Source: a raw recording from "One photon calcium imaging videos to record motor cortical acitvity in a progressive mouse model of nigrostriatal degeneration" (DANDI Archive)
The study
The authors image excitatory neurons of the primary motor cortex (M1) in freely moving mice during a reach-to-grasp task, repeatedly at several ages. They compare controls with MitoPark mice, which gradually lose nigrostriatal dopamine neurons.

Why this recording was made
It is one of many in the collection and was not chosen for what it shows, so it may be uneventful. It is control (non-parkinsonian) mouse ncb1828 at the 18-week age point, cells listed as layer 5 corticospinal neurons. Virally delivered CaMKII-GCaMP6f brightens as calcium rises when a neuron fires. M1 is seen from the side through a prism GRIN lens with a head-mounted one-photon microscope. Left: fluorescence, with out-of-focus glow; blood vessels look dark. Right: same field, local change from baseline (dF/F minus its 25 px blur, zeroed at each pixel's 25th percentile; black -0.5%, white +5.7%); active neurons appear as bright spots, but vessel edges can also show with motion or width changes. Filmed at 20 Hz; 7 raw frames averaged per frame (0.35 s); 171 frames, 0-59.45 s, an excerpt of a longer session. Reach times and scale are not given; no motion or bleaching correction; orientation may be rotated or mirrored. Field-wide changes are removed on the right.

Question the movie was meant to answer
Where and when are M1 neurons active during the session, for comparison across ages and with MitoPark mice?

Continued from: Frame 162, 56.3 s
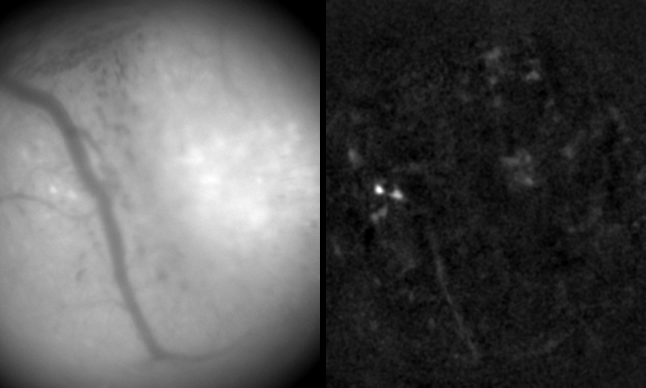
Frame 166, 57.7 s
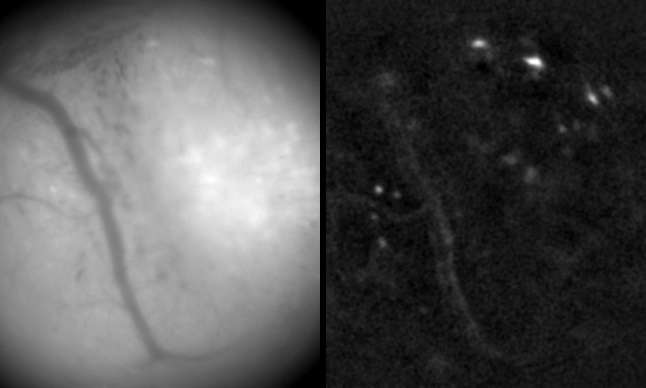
Activity swings back from the neurons across the large vessel to the edge cluster. Two well-separated edge neurons begin to emerge from a dim, diffuse group at 56.7–57.0 s and climb with every frame, until by 57.7 s both show in the raw fluorescence. A rise lasting about a second suggests accumulating or accelerating spiking rather than one short burst. Farther along the edge, a neuron with a thin taper, probably the base of a dendrite, is barely visible at 57.0 s and bright by 57.7 s, with a weaker neighbour rising beside it. These overlapping but staggered onsets again fit partly shared drive.

Across the vessel, the pair dims steadily, one site faster than the other, which supports separate neurons whose spiking is tapering. A small site nearby lights up late, at 57.7 s. Deeper, a blurred patch weakens to two faint sites.

The vessel broadly brightens from 57.0 s, through movement, focus or narrowing, but the edge neurons had already begun rising and lie well away from it.

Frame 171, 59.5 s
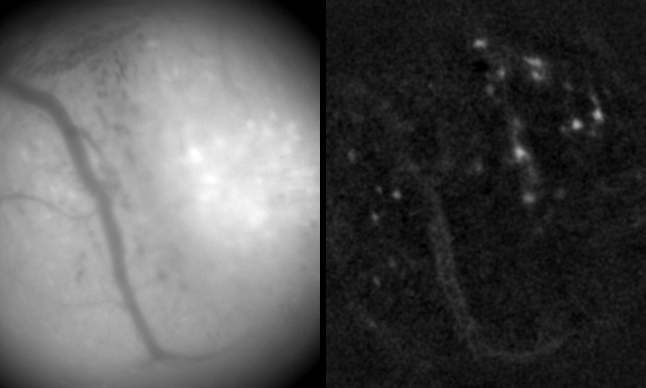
Firing moves from the edge cluster to deeper neurons as the excerpt ends. The two dominant edge cells decline gradually from about 58.1 s, so their spiking is probably tapering. A neuron between them rises at 58.1 s and peaks near 58.4 s with a thin process toward the edge, probably its apical dendrite, then fades. A small site touching the brightest cell holds as that cell dims, suggesting a separate neuron.

Deeper in, a diffuse patch at 58.8 s resolves into a column of sites by 59.1 s, and one sharp soma dominates at 59.5 s, also visible in raw fluorescence. The trail from it toward the edge could be its apical dendrite or blurred, aligned neighbours. Vessel lines at 58.8–59.1 s suggest movement that may shape the patch, but the soma keeps strengthening as that pattern changes. Farther along the edge, the tapered neuron fades and two others are bright by 59.5 s.

Across the vessel, two adjacent sites swap dominance by 59.1 s, supporting distinct neurons. Without reach times, none of these turns can be tied to movement.

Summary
Layer 5 corticospinal neurons integrate synaptic input on their dendrites and, in other work, send motor commands to the spinal cord. When they spike, calcium enters and GCaMP6f brightens, so each flash reports recent firing. Here firing was sparse and kept changing hands: a few neurons were bright at any moment, mostly in a cluster near the field's edge, with fewer farther inside the field and across the large vessel. About ten sites were active at 0 s and almost none at 2.4 s. Edge cells then peaked in staggered turns (7.0–16.4 s), and activity was broadest near 20 s, with about sixteen sites at once. Two neighbours burst within about 0.3 s of each other (31.5–32.2 s). One stayed intense until about 37 s with surges at 33.2 and 35.0 s, probably by repeated spiking, while its partner fell silent. After a second lull near 50.0 s, a largely different set rose within a second. Activity moved across the vessel around 54–56 s, back to the edge by 57.7 s, and to inner neurons by 59.5 s. Near-common onsets with unequal time courses suggest partly shared input.

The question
This movie answers the question partly. Where is fairly clear: compact active neurons concentrate in the edge cluster (16.4, 32.2 and 59.5 s), in raw fluorescence as well as in relative change, with other cells farther inside the field (49.3 and 59.5 s) and across the vessel (32.2 and 56.3 s). Which direction is cortical depth is not given. When is clear within the excerpt to about 0.35 s, including the lulls at 2.4 and 50.0 s and the recruitment after them, but not relative to reaching, because reach times are missing. Apparent location also depends on indicator expression, focus and subtraction of field-wide changes, so quiet areas are not proven silent. Cells near the rim are stretched around it, probably by the lens, so their shapes say little about dendrites. One control animal at one age cannot show effects of ageing or dopamine loss; it supplies only a reference.

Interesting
1. Some neurons stay bright for seconds while close neighbours fire briefly (31.8–37.1 s). This could mean differences in persistent input or excitability. Moderately confident of the contrast, less of its cause, since calcium buffering also prolongs signals and an overlapping second cell probably contributes. Test with simultaneous electrophysiology and repeated trials.

2. The same neurons are recruited together again. Two inner cells in a row switch on together at 45.2 and 48.6 s and follow each other over the minute (correlation 0.70), while the third in the row joins only the second time (0.34). They may share input. Low to moderate confidence from two episodes, one during slight movement. Test co-activation against time-shuffled traces across whole, motion-corrected sessions, aligned to reaches.

3. Thin processes light with somata and sometimes vanish first (19.6–21.0 and 51.1–52.5 s). They are probably apical dendrites invaded by back-propagating spikes, with faster calcium clearance or merely weaker signal. Low to moderate confidence, because neighbours can mimic a process: one taper, bright at 32–36 s, stayed dark when the same spot fired at 7–10 s. Test with sparse labelling and two-photon imaging of soma and dendrite together.

